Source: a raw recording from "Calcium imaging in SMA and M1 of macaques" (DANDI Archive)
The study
The authors image calcium in projection neurons in deep layers of the supplementary motor area (SMA) or primary motor cortex (M1) of four awake rhesus macaques, at rest or reaching to touchscreen targets, to compare activity across conditions and test for synchrony and repeating sequences.

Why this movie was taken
It is one of many recordings in that collection, not chosen for what it shows. Monkey U (male, 4 years) is at rest, with no task or stimulus; the field is deep SMA. AAV-delivered GCaMP6f, mainly in projection neurons, brightens as calcium rises with firing. A head-mounted one-photon miniscope images through an implanted gradient-index lens. Left: raw fluorescence, mostly out-of-focus glow. Right: same field as local dF/F above each pixel's 25th percentile in this clip, glow removed, black 0 to white +1.8%; fine speckle is noise, and tissue movement can outline vessels or steady spots. The clip has 150 frames over 0 to 29.8 s, about 0.2 s apart, each averaging two raw frames (10 Hz), with pixels binned 4x4. The excerpt was placed around one randomly chosen event from the authors' table. No motion or bleaching correction; spatial scale not recorded; orientation may be rotated or mirrored.

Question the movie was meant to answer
Which neurons in this field, if any, change in calcium while the animal rests, when, and is their activity related in time?

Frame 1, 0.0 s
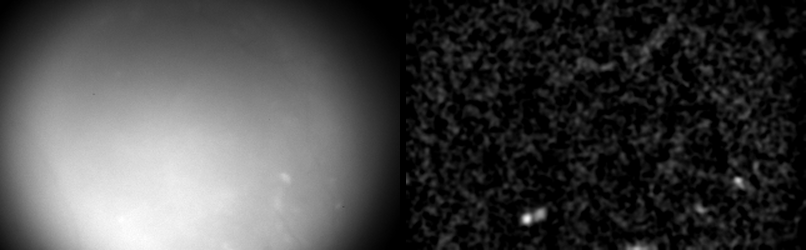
Deep SMA holds projection neurons, probably pyramidal cells of layer 5 for the most part, whose axons leave for targets such as M1, striatum and spinal cord. When such a cell fires, calcium enters through voltage-gated channels, binds GCaMP6f and raises its fluorescence. The indicator rises quickly but decays over several hundred milliseconds, so each signal reports a recent burst or run of spikes rather than single spikes. With the monkey at rest and no cue, the recording asks which cells are driven by ongoing cortical input, and whether they fire together.

The network is already sparsely active. Two adjacent spots stand well above their own baselines, with another at the edge of the field, a weaker one on the far side and a fainter one between those last two. The brighter of the pair coincides with a faint raw spot, which supports a labelled cell body; its partner could be a second neuron or a process of the same one. By contrast, the most distinct raw spot shows no dF/F rise, so that probable cell is bright but near baseline. Most of the field is at noise level, meaning silent, unlabelled or out-of-focus cells. One frame cannot separate onset from decay, or firing from tissue movement.

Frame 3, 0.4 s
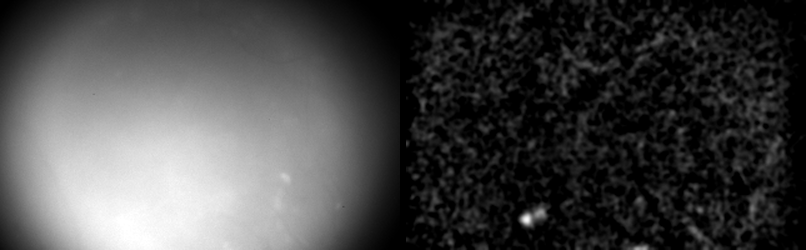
The adjacent pair is still in an elevated calcium state. Both spots stay in place across three successive samples without clear dimming beyond noise, and the spot at the field edge also persists. Continued spiking, driven by ongoing input, would hold calcium level in this way. However, 0.4 s is too short to exclude slow decay from a large calcium load, because a slowly clearing cell would lose little in that time. Shared elevation, without a visible onset, does not establish synchrony.

The weaker far-side signal behaves differently: it stretches and shifts obliquely before its compact form disappears, leaving a faint streak further along. A firing cell body should brighten and dim in place, so counting this as neuronal activity now looks doubtful. Blood cells and plasma gaps moving through a small vessel fit better. Sideways tissue motion is less likely, because the steady raw spots hold their positions. Nearby, a streak appears along a vessel seen in the raw image, favouring a vascular source there. The most distinct raw spot remains at baseline.

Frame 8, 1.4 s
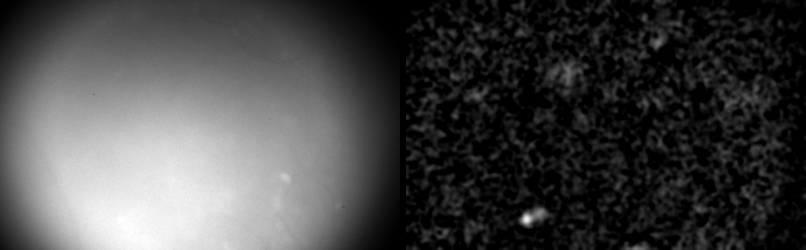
The adjacent pair stays on a calcium plateau for another second, with neither spot clearly losing brightness beyond noise by 1.4 s. A single short burst should already be fading as the cell clears its calcium, so repeated spiking under continuing synaptic drive is now the better explanation, although very slow clearance is still possible. Because the ratio between the two spots does not change, this interval does not tell two neurons from one cell and its process. The edge signal behaves differently: it weakens steadily in place, as expected for a cell whose firing ended before or near the start of the clip.

The far-side signal reappears, shifts obliquely over successive samples, vanishes, then returns briefly as a streak. This repetition strengthens the case for blood flow through a small vessel over neuronal firing. Elsewhere, a broad, dim patch becomes clearer in the upper field. It could be a cell or neuropil below focus, but it barely exceeds the noise. No onset yet links any two cells in time.

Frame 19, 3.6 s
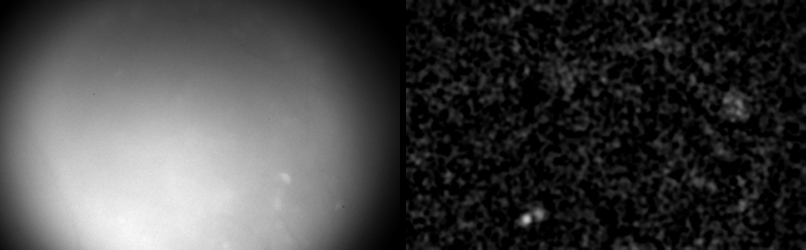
A source near the dim lens margin, on the far side of the field from the pair, switches into a raised-calcium state, giving the clearest onset caught so far. It emerges from noise between 1.4 and 1.8 s, is strongest at about 2.6 s, and remains visible at 3.6 s. It stays in place, unlike the shifting far-side streak, so neuronal activity is more likely than blood flow. Its broad, soft outline and lack of a distinct raw spot suggest a cell body out of focus, or a patch of active neuropil. Lasting more than a second, it probably reflects several spikes rather than one.

Other sources do not rise with it. The pair holds its plateau to about 3 s and only then begins to dim. A plateau this long, followed by a fall, is the best evidence yet that both were being driven by repeated spikes that have now tapered. Both leave the plateau within about half a second of each other, which fits shared input to two neighbours or two parts of one cell. The broad upper patch, also fixed in place, stays weakly raised, which makes a deep calcium signal more plausible. This offset timing argues against a field-wide synchronous event here.

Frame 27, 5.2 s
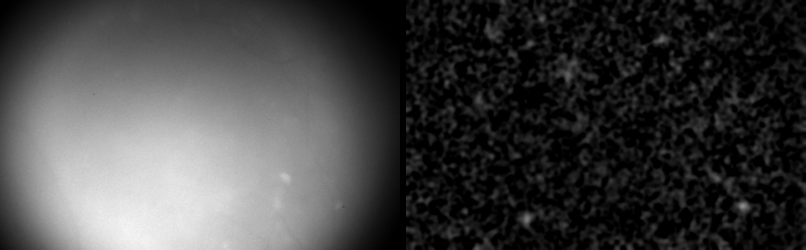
The adjacent pair is returning toward resting calcium, but its members do so at different speeds. The partner drops sharply between 3.6 and 4.2 s and is then close to noise, while the brighter cell dims more gradually and still stands out weakly at 5.2 s. Two neurons that left a shared active period and cleared calcium at different rates would do this, although a thin process of the same cell could also clear calcium faster than its soma.

The source near the lens margin stays elevated until about 4.6 s, then fades to noise by 5.2 s, so its active episode lasted roughly three seconds. Its brief strengthening at 4.4 s could be a few more spikes, but only one sample is clearly raised. The broad upper patch persists throughout. Its overlap with the margin source is too weak to show coupling.

The far-side signal again stretches into an oblique streak at 3.8 s, as blood flow would. The compact spot seen at 4.6 and 5.2 s is a different site, further along and over a steady raw spot, so a labelled cell is possible there, although its rapid flicker leaves a passing vessel signal open. At the upper field edge, a faint rise begins at 5.0 s.

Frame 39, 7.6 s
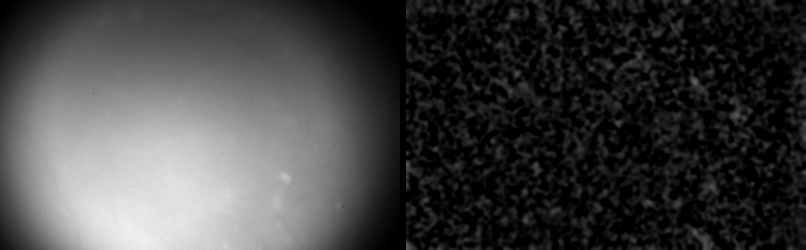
The imaged population returns close to baseline, as the remaining active sources clear calcium faster than new spiking replaces it. The brighter member of the pair is still visible at 5.6 s but fades toward noise over the next two seconds, consistent with calcium clearance and GCaMP6f decay after firing stops. The broad upper patch fades over a similar period, though both are too dim to show that their endings are linked.

One exception is a compact source at the upper field edge. Its faint rise at 5.0 s steepens to a peak by 5.4 s, stays raised to about 6 s, then weakens in place until it is almost lost by 7.6 s. A short burst in one cell probably explains this, as other compact sources do not rise with it.

The spot over the steady raw spot disappears between 5.2 and 5.6 s, faster than the other sources lose their signal, so a few spikes alone do not explain it well. A passing vessel signal or slight tissue movement at that contrast edge fits better. The faint vessel streak at 7.6 s likewise favours a non-neuronal source.

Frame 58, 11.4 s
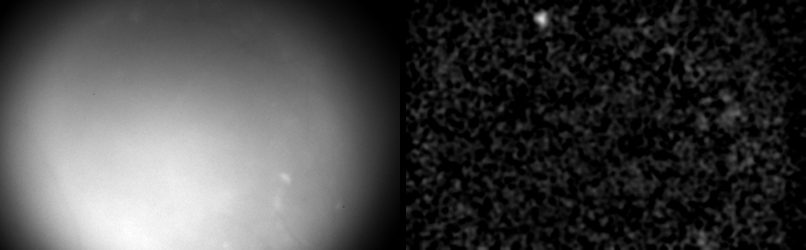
The neuron near the upper field edge fires strongly after a quiet stretch. A faint hint appears at its position by 10.2 s, it climbs to its brightest sampled level at 10.8 s, and it is clearly dimmer but still strong at 11.4 s. Its compact, fixed shape, and a raw spot that brightens at the same place, support a cell body loaded with calcium by a burst of spikes. It lies at the same spot as the source that rose at 5.0 to 5.6 s, so this is probably a second and stronger burst of one cell.

The quiet stretch was not empty. A soft source in the lower field stands out at 8.4 to 8.8 s and then sinks to a weak, flickering level. It stays in place and lacks a distinct raw spot, so a few spikes in an out-of-focus cell, or brief neuropil activity, are both possible.

No other compact source rises with the upper-edge burst, so it looks private to this cell, perhaps driven by local or long-range input. A diffuse brightening toward the lens margin at 11.4 s is too close to noise to call a response. The oblique streaks at 9.6 and 10.2 s come and go within a sample or two, which again fits vessels better than firing.

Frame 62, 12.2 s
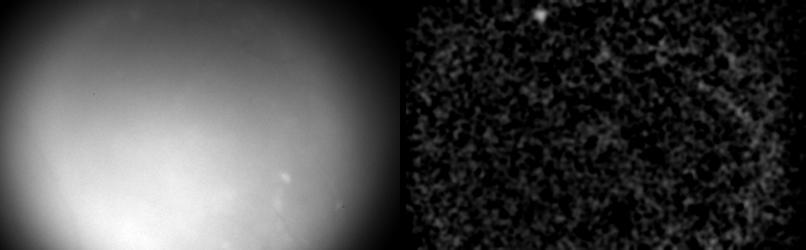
The neuron at the upper edge is clearing the calcium from its burst, but slowly: about half of its peak signal remains at 12.2 s, 1.4 s after the peak. The decline is smooth within noise, with no step or second rise that would mark late spikes. GCaMP6f responses to a few spikes usually fade faster, so either sparse spikes slow the fall or this cell clears a large load slowly. The smooth shape does not require the spikes.

No second cell clearly joins it. The diffuse patch toward the lens margin largely sinks into noise within one sample of 11.4 s, too fast for indicator decay, which supports not counting it as a response. A faint oblique streak near the same margin stands out at 12.2 s, and its line shape suggests a vessel edge or tissue motion. This remains one cell's activity, with no sign of coordinated firing in the field.

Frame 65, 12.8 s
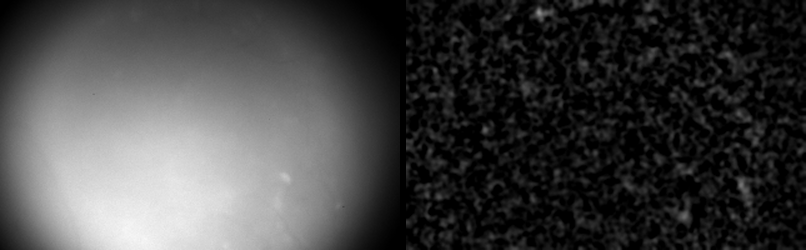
The neuron at the upper edge keeps clearing its calcium. Its signal falls in place from 12.2 to 12.8 s, to about a third of its peak, and is weak but still visible. The fall continues the decline seen before it, as expected for calcium clearance and GCaMP6f decay after firing has tapered or stopped.

The oblique streak near the lens margin recurs in altered form through 12.6 s, then breaks up. At 12.6 s several narrow bright lines lie beside dark bands while the steady raw spots shift very slightly together, which suggests small tissue displacement at vessel or lens-edge contrast rather than several cells firing. The elongated far-side signal also shifts between samples. A soft spot at 12.8 s, near steady raw spots, could be a weak calcium rise, but one sample cannot separate it from motion. No coordinated firing is evident.

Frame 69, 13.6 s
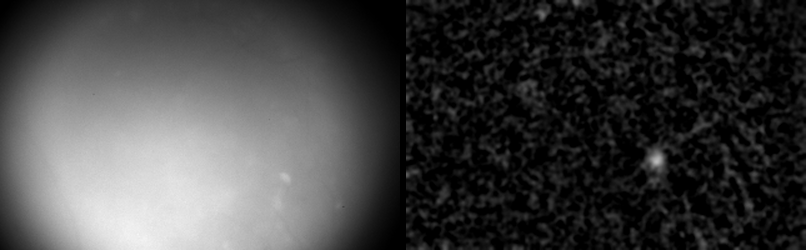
A neuron in the lower half of the field, near the steady raw spots, starts to fire after being quiet at 13.2 s. Its calcium signal is clear by 13.4 s and much stronger at 13.6 s, which fits GCaMP6f's fast rise during a burst, with a peak perhaps still to come. A thin line begins to extend obliquely from beside it at 13.6 s. The cell body itself is round and stays in place, so firing is the best explanation for the source.

The upper-edge neuron remains weakly loaded, so the new burst begins late in its decay, not with its onset. A separate soft source in the upper field, well apart from the broad patch of the first seconds, is weakly raised, most clearly at 13.2 s. Its broad outline suggests a cell slightly out of focus, firing a little. One staggered sequence like this could be chance. The soft spot left open at 12.8 s brightens at 13.0 s, then vanishes by 13.2 s. Calcium in the other cells takes a second or more to clear, so a passing vessel signal or tissue movement is likelier than a calcium rise.

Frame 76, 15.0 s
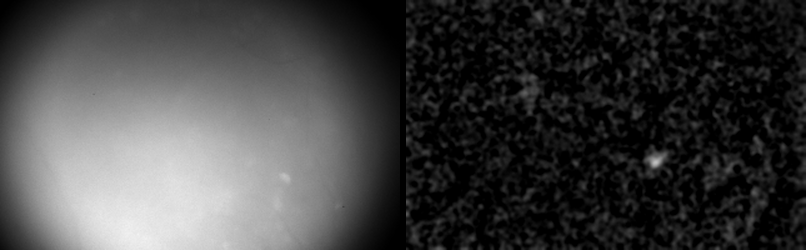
The lower-field neuron reaches its calcium peak and then begins to clear the load. Its signal climbs from 13.6 s to its brightest sampled level at 14.0 s, then falls in place to about half of that by 15.0 s. The rise lasts over half a second, longer than GCaMP6f needs for one short burst, so spikes probably kept arriving until about 14.0 s. The smooth fall needs no further spikes.

A thin line runs from the cell between 13.6 and 14.4 s, strongest at the soma's peak, and forks at its far end. Its attachment, its branching and its appearance with the burst make a calcium-filled dendrite the better reading. It fades before the soma does, as thin dendrites often do: in mouse layer 5 neurons, calcium signals rise and decay more slowly in the soma than in dendrites (PMC6974354). Separate segments near the lens margin shift further along a curved path between 14.4 and 14.8 s, which favours blood cells or plasma gaps in a vessel.

The upper-edge neuron stays weakly raised to about 14.4 s and then dims, and the soft upper-field source flickers weakly. No second cell body joins the burst, so it again looks private.

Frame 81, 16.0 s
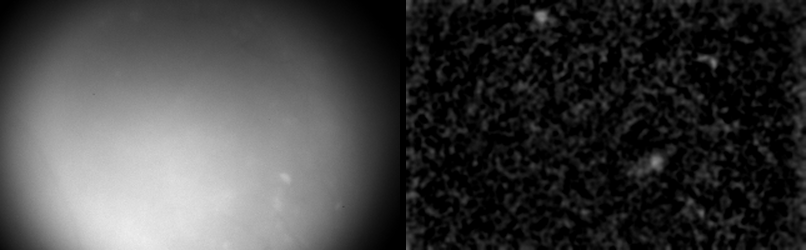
Two sources become active while the lower-field neuron is still clearing its calcium. A neighbour touching that neuron is faint at 15.2 s, clear by 15.4 to 15.6 s and dimming again by 15.8 to 16.0 s. It sits where a soft source rose briefly near 8.6 s, when the lower-field neuron was quiet. It also rises more than a second after that neuron's own peak, so passive spread of one calcium signal is unlikely. A second neuron firing a few spikes fits best, though the bridge between them at 15.4 s keeps a dendrite with its own local signal possible. The first neuron keeps declining smoothly, about 2 s past its peak, at a rate that needs no late spikes.

The upper-edge source, in the same place as the cell that fired near 10.8 s, jumps from a weak level at 15.4 s to bright at 15.6 s and stays raised: a fresh burst. It follows the neighbour's rise by only a sample or so, too little evidence for coupling from one pairing.

The soft upper-field source fades after 15.4 s. A short curved streak shifts a long way between 15.8 and 16.0 s, favouring an object moving in a vessel.

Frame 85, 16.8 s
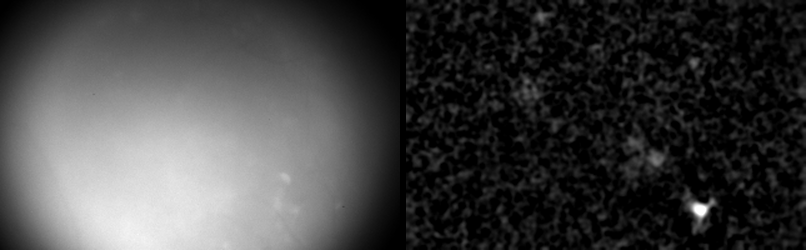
A third neuron, near the steady raw spots, fires the strongest burst so far. Its calcium is weak at 16.0 s, clear by 16.2 s, and rises in place to 16.8 s, when its centre reaches the top of the display range, so a peak cannot be judged. A rise lasting over half a second suggests spikes kept arriving. A raw spot brightens at the same place, confirming a real fluorescence increase. From 16.4 s three short arms radiate from the body, strengthening as it does; their attachment and shared timing favour dendrites filling with calcium, probably from back-propagating spikes. The far end of the longest arm, seen at 16.6 s, is lost within a sample, so a vessel could contribute there.

Other cells do not share this surge in strength. The upper-edge neuron clears its calcium, while the lower-field neuron dims slowly and its first neighbour fades. A different soft patch appears on the opposite side of the lower-field neuron at 16.6 to 16.8 s, and is probably the start of activity in another, deeper cell. The soft upper-field source is faintly raised again, too weakly to show coupling. The curved streak keeps shifting, favouring a vessel.

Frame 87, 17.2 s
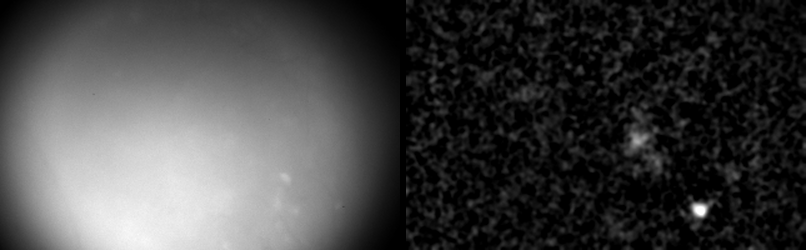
A second neighbour of the lower-field neuron starts to fire. It lies on the opposite side from the neighbour that flared near 15.4 s, so it is a separate source. Its signal is weak at 16.8 s, spreads into a soft patch by 17.0 s and gains a brighter core by 17.2 s, while the lower-field neuron itself keeps dimming. These opposite trends favour two cells over a soma and its own dendrite. The broad outline suggests an out-of-focus cell or local neuropil.

The strongly firing neuron near the raw spots remains heavily loaded, its centre still at the top of the display, but its raw spot is fainter by 17.2 s, so its calcium is already past its peak. Its arms shrink to stubs and lose proportionally more signal than the body. Thin dendrites clear calcium faster than a soma, so this fits, although a passing vessel signal could contribute to the longest arm.

The upper-edge neuron sinks toward noise and the soft upper-field source weakens. The second neighbour's rise follows the strong burst, but one such pairing does not establish coupling.

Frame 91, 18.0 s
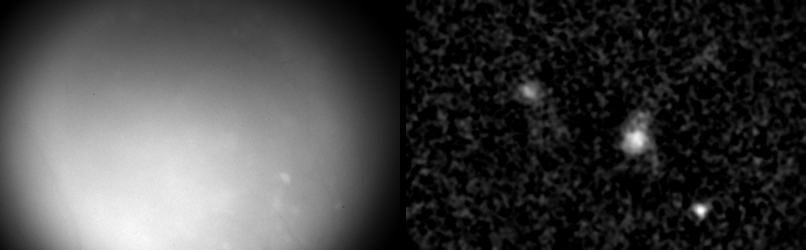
The second neighbour of the lower-field neuron is now firing in a sustained run. Its soft patch gathers into a bright, round core that climbs in place at every sample from 17.2 to 18.0 s, so calcium keeps arriving. This supports a cell body, probably slightly out of focus. A dim lobe on one side persists and strengthens by 18.0 s, and could be a proximal dendrite or another deep cell. The lower-field neuron itself fades toward noise, which further favours two sources.

The soft source in the upper field, weakly raised for several seconds, gathers into a compact spot by 17.8 s and brightens at 18.0 s, so it is probably a neuron stepping up from low-rate firing. Its rise overlaps the second neighbour's but starts later, which could reflect shared input or chance.

The strongly firing neuron is clearing its load, its bright core shrinking. Its arms linger at 17.4 s and are close to noise by 17.6 to 18.0 s, while the soma still holds about half its signal. Processes that rise with the soma and clear sooner support the dendrite reading.

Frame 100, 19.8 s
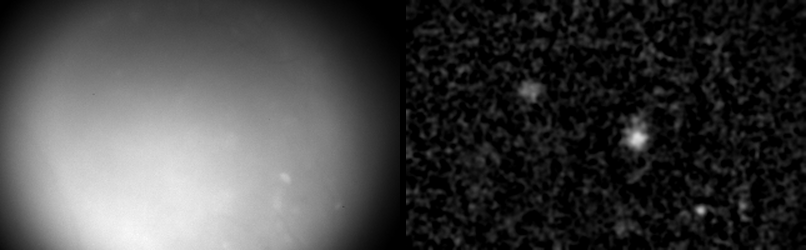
The second neighbour of the lower-field neuron reaches the peak of its run and begins to clear calcium. Its core climbs from 18.0 s to its brightest around 18.4 to 18.6 s, stays high at 18.8 s, then dims in place through 19.8 s, so spikes probably kept arriving for more than a second before tapering. Its side lobe fades earlier than the core. A proximal dendrite clearing faster would fit, as would a separate, weaker deep source.

A compact source at the upper field edge, in the same place as the cell that burst earlier, appears at 18.4 s and is weak by 19.6 s, consistent with a short burst. The upper-field neuron holds nearly level from 18.2 to 18.8 s, then slowly fades, while the strongly firing neuron keeps clearing its load. Near the dark speck, over a steady raw spot, a compact source rises at 19.2 to 19.4 s and weakens by 19.8 s, perhaps a few spikes in a labelled cell.

Four sources are thus raised together near 18.4 s, but their rises were spread over about two seconds. The overlap partly reflects slow calcium decay, and so does not show synchronous firing; shared slow drive or chance could explain it.

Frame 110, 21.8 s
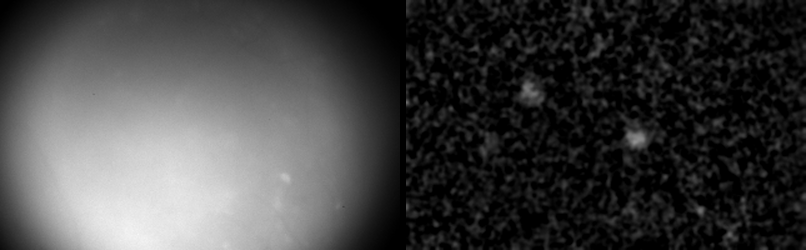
The second neighbour of the lower-field neuron is winding down slowly, its calcium falling in place from 19.8 to 21.8 s to about 40 per cent of its peak. The fall is smooth, with no bump to mark a late spike. It is slower than in the lower-field neuron or the upper-edge cell, so this cell either clears a large load slowly or fires ever fewer spikes as it declines. The trace cannot tell these apart.

The upper-field neuron has stopped fading: it dips at 20.0 to 20.2 s, then returns to a level at or slightly above where it began. This favours sustained low-rate firing over simple decay. The strongly firing neuron, by contrast, fades steadily and is weak by 21.8 s.

A soft, fixed source beyond the upper-field neuron appears by 20.4 s, persists at 20.8 s and fades by 21.4 s, probably a few spikes in an out-of-focus cell or neuropil. Its signal clears in about a second, which shows that calcium need not linger in every source. It starts while the second neighbour is declining, and no other source clearly rises with it, so the active cells still follow separate schedules.

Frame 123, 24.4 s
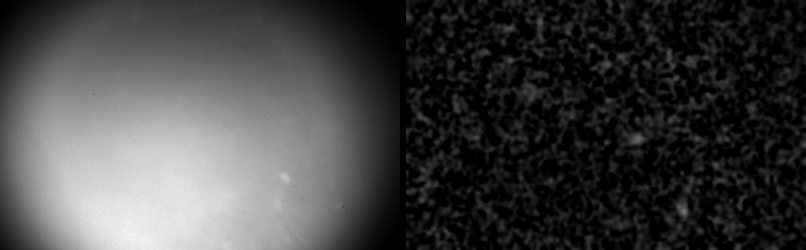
The two neurons that stayed active longest now wind down. The upper-field neuron is slightly brighter at 22.2 s, though barely beyond noise, then dims in place from 22.6 s until it is weak at 24.4 s. The lower-field neuron's second neighbour appears to hold level from about 22.4 to 23.2 s, then dims from 23.4 s, leaving a small, weak core. The apparent pause is no larger than the noise, and one slow smooth decline fits its whole fall from the peak, so continued sparse firing is possible but not shown. Likewise, a shared withdrawal of drive cannot be inferred from two slow declines that overlap.

No strong new burst appears elsewhere. The upper-edge site brightens faintly at 23.8 to 24.2 s, perhaps from a few spikes. The short streaks near the lens margin at 23.2 and 23.6 s change shape quickly and lie near a dark speck in the raw image, favouring a vessel signal over firing. A soft spot at 24.4 s overlies a steady raw spot and was absent at 24.0 s. It could be a calcium onset, but a passing vessel signal or motion explains it equally well so far.

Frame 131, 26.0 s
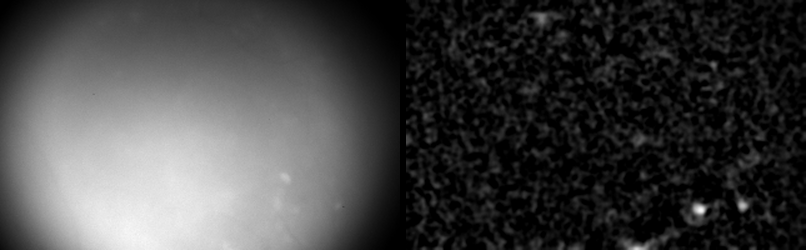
Several sources start up within about a second. The first pair begins at 25.0 s. A source at the lower field edge, where a cell was fading at the start of the clip, climbs to a peak near 25.4 s. A thin process runs from it into the field from 25.0 to 26.0 s. Its attachment and its appearance with the rise favour a dendrite filling with calcium, although a shifted vessel edge is not excluded. A compact source beside the dark speck, over a steady raw spot, rises from 25.0 to 25.4 s and stays raised. The raw spots have not shifted enough to produce it, so firing is likely.

A second pair follows. The neuron near the steady raw spots, in the same place as the cell that fired strongly at 16.8 s, begins a new burst: faint at 25.8 s and high in a compact core at 26.0 s, with the peak perhaps still to come. The upper-edge neuron also rises at 26.0 s. These two had started within about 0.6 s of each other before, near 16 s, but in the opposite order, so two pairings only hint at shared input.

The second neighbour of the lower-field neuron stays weakly raised. The soft spot at 24.4 s vanishes within one sample, too fast for calcium.

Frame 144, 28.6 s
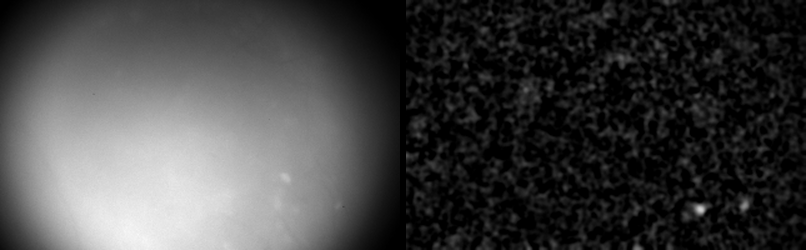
The neuron near the raw spots reaches its calcium peak at about 26.4 s and then clears the load. Its signal falls smoothly in place and is still clear at 28.6 s, at nearly the same pace as after its burst at 16.8 s. Two bursts with matching slow declines point to slow clearance, calcium buffering by the indicator, or both, more than to a repeated tail of late spikes. Three arms again extend from the soma at 26.2 to 26.8 s, in the same directions as before, and again fade within about a second while the soma stays bright. Their return in the same places makes dendrites, invaded by the burst, the best explanation.

The upper-edge source peaks at 26.2 s and is weak by 27.8 s, probably a short burst. The two cells overlap here, but the upper-edge cell also fired without this partner at 5.4 and 10.8 s, so coupling remains unproven. The lower-edge cell also fades slowly in place.

The source beside the dark speck dims by 26.8 to 27.0 s and rises again from 27.4 s, which fits a second run of spikes better than tissue motion, since the raw spots hold still. The lower-field neuron's second neighbour sinks toward noise.

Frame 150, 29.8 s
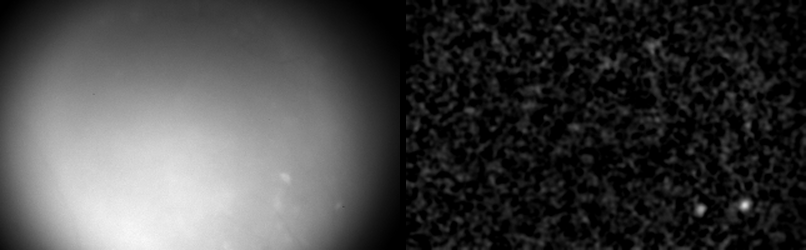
The neuron near the raw spots keeps clearing calcium, dimming gradually in place from 28.6 to 29.8 s. It remains clearly raised about 3 s after its peak, as it did the same time after its earlier burst, so slow clearance is enough to explain it and late spikes need not be assumed.

The source beside the dark speck probably begins a fresh burst just as the clip ends. It is weaker and changes shape between 28.8 and 29.4 s, spreading into a soft patch, then becomes compact by 29.6 s and bright and round at 29.8 s. That quick gathering into a soma-like core, over a labelled raw spot that has not moved, favours firing. A passing vessel signal may explain the shifting outline beforehand, and no decay can be seen to settle it.

The rest of the field stays near noise. Over the whole clip, several neurons fired in separate episodes lasting about one to several seconds; these often overlapped. The upper-edge neuron and the neuron near the raw spots began within about 0.6 s of each other twice, too few times to establish a pairing, and no field-wide synchrony of the cell bodies was seen.

